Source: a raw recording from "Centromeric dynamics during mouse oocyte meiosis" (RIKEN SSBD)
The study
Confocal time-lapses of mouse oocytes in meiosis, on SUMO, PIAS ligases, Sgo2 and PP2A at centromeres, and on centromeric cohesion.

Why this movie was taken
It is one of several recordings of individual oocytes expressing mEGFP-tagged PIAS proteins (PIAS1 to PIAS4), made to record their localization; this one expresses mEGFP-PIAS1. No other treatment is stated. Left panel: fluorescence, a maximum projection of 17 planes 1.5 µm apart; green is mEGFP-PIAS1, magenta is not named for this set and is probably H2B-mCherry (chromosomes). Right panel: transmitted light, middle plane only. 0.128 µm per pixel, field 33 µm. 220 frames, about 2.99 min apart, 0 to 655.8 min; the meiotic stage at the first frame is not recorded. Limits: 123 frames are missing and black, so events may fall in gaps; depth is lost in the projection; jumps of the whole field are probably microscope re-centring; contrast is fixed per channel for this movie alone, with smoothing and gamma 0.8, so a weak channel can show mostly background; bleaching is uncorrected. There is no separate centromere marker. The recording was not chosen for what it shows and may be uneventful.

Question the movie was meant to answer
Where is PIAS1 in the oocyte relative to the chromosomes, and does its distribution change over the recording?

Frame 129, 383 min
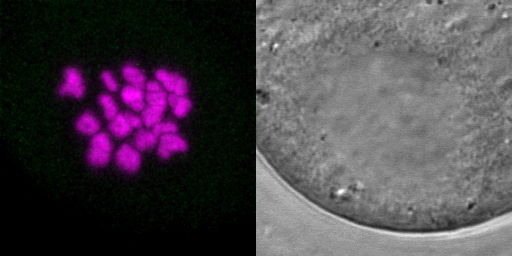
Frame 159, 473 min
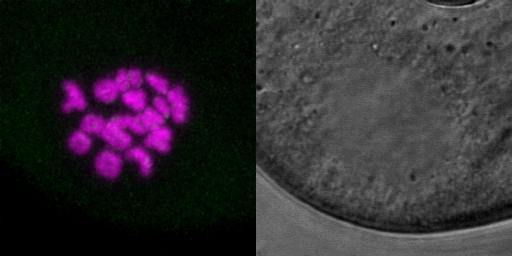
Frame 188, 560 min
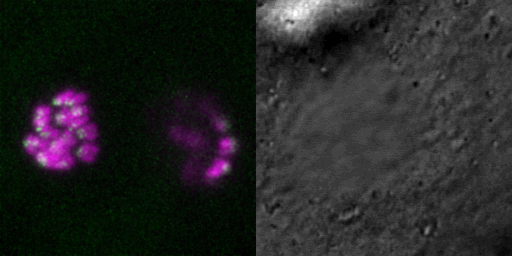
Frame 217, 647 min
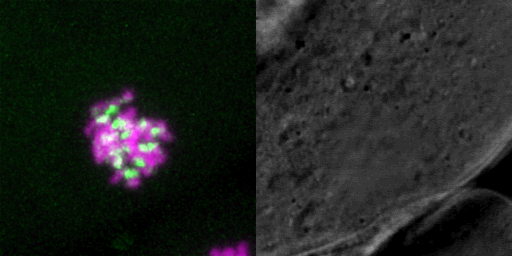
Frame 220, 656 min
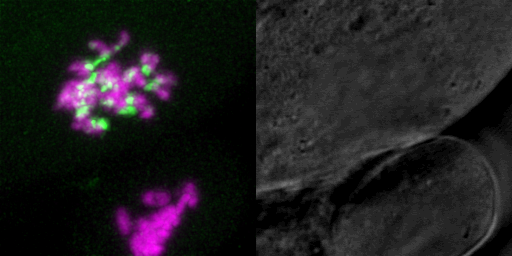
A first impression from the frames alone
Sister chromosome sets inherit PIAS1 equally at anaphase but have opposite fates: polar-body chromosomes are bare while the oocyte set is at its brightest. At 548-554 min both separating sets carry PIAS1 foci of similar number and brightness. By 656 min the polar-body chromosomes are bright in the chromatin channel and still condensed with protruding arms, yet carry no foci. The sliver in view from about 620-626 min already lacked them. The oocyte set has by then gained about threefold. Diffuse PIAS1 is lower but present in the polar body, so lack of supply alone may not explain the loss. Inference: the polar body may lose the kinase, SUMO or docking activity that holds PIAS1 at (peri)centromeres, although its chromosomes have not visibly decondensed.

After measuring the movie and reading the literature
Polar body chromosomes lose PIAS1, egg chromosomes gain it
In all four dividing mouse eggs that could be checked (three with tagged PIAS1, one with tagged PIAS2), the chromosomes discarded into the polar body ended with little or none of the protein while those kept by the egg were bright, and the loss itself was filmed in two of the four.

What cannot be tested comes first: no marker for SUMO, Sgo2, kinases, cohesin or centromeres is present, so the proposed cause is untested. What is seen is a difference in fate. In 4 of 4 dividing oocytes with both sets visible late (3 PIAS1, 1 PIAS2), chromosomes in the first polar body end bare or nearly bare while the egg's are bright. The loss is filmed in 2 of the 4.

In L2, both anaphase sets carry similar signal (mean excess 20.2 and 19.3) and 16 foci each one frame later, though the departing set is then somewhat weaker (67 against 86). By 656 min the egg set has 27 foci, many clipped, and the polar-body set none: spot signal 4.0 against 3.1 in its cytoplasm. Its chromatin is as bright as the egg's. This rests mainly on one frame, and the loss is off screen. The early sliver at 620-626 min is too small to judge.

PIAS1 L13 follows the polar-body set through the furrow. Its foci start fewer than the egg's, dip, reach 12 at frames 200-201 and vanish by 214, while cytoplasmic signal stays at 41 to 47. The late egg set is seen only in edge slivers, bright in most but not at frame 211. PIAS1 L6 ends with a few weak residual peaks in the polar body beside a bright egg set. PIAS2 starts near equal, dips, recovers, and loses its polar-body foci within about 18 min. PIAS1 L9 and PIAS4 L9 do not divide in the frames viewed.

Maximum projection is unlikely to create the final difference: it keeps bright foci, and a set that leaves the stack also loses H2B, as L2 frame 188 shows. Focus could explain the PIAS2 dip, where H2B was not measured. Missing frames hide the loss in L6. Bleaching was unequal between sets in two movies but does not fit a rise followed by a fall. Lack of supply fits L6 best (cytoplasm about a quarter of the egg's) and L13 worst.

The best reading, an inference, is that the polar body stops holding PIAS on chromosomes. General decline of the polar body is a serious alternative root cause: H2B fades in L13.

The likely source, Ding et al. 2018, could not be read and may already show this. The nearest paper I opened, PMC12436617, cites it for SUMO and PIAS maintaining pericentromeric cohesin after anaphase I. What may be new is only the polar-body comparison; my searches did not find it. Staining SUMO, Sgo2 and centromeres in fresh polar bodies, and filming both sets continuously, would decide.

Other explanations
1. Early polar-body decline: about 0.35 as the root cause (a cause of lost retention, so it overlaps with the best explanation). For: H2B in the L13 PB falls from about 120 to 90 and its chromosomes change shape. Against: chromosomes stay condensed and the PB outline intact in L2 and L6; PIAS2 PB chromosomes still rearrange after the loss.
2. Lack of supply: about 0.15 as sole cause. For: PB cytoplasm is about half the oocyte's in L2 and PIAS2 and about a quarter in L6. Against: steady PB pool in L13 during loss; proportional scaling predicts visible foci in L2 and L6 (about 27 in L6, 4-8 observed).
3. Projection, depth or cropping: about 0.03 for the final difference. PB H2B matches the oocyte's in L2 and L6; a set truly leaving the stack loses H2B too (L2 frame 188, H2B 54). The brief dip is less secure: H2B was checked for L13 (118-121 at frames 192-194), but PIAS2 values were cut off in the output, so focus may explain the PIAS2 dip.
4. Bleaching: about 0.04. In L13 and PIAS2 the PB was tracked with the oocyte set mostly out of field, so exposure was unequal. Against: PB foci rose before they fell.
5. Display scaling or saturation: below 0.02; makes the oocyte gain a lower bound only.
6. Wrong identity: below 0.03. L13 was followed through the furrow, with one re-centring in frames 189-192.

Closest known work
Nearest opened: PMC12436617 (selected passages). It cites Ding 2018 for SUMO and PIAS being required for pericentromeric cohesin maintenance after anaphase I. Same: post-anaphase PIAS. Left as possibly new: the loss from polar-body chromosomes against gain on the oocyte set; the passages returned do not make that comparison.
PMC8629431 (selected passages): MI-MII conversion depends on the spindle-chromosome complex, not the cytoplasm (abstract). A contrast: here sets from one division diverge by compartment. No PIAS or PB localisation in the passages returned.
PMC9194678 (selected passages): PML with SUMO2/3 around MII chromosomes; no PIAS, no PB comparison in the passages returned.
PMC11496499 (selected passages): Aurora-B SUMOylation in mouse oocytes; no PB fate in the passages returned.
PMC5612927 (abstract only): Mps1- and Bub1-dependent Sgo2 localisation; a lead only.
PMC4616058 (abstract only): SENP3 on spindles; a lead only.

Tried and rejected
First spot count was invalid for second objects in a frame: the peak finder altered its input and gave infinite noise values. Rerun with copies and a robust noise estimate; only the rerun is used.
Positive control: in L2, L6 and PIAS2 the rerun finds 12-30 foci in well-visible late oocyte sets, with 0-2 in matched rings. In L13 signal-to-noise is low: it finds only 5-6 in the early oocyte set and 0-3 in late oocyte slivers, but 12 in the PB at frame 201 against 0 at 214. Ring noise is high at L13 frame 205 (ring top 47).
Contrary measurements: weaker departing set in L13 (183-187) and L2 (186); residual L6 PB peaks; L13 oocyte sliver without foci at 211; small diffuse excess on L2 PB chromatin (2.7); low L6 PB cytoplasm.
Not run: H2B brightness of the PIAS2 PB set through its dip and loss (that output, a check, was truncated). PIAS4 L9 and PIAS1 L9 do not divide in the frames viewed. PIAS3 and the second PIAS4 movie were not opened (limit).

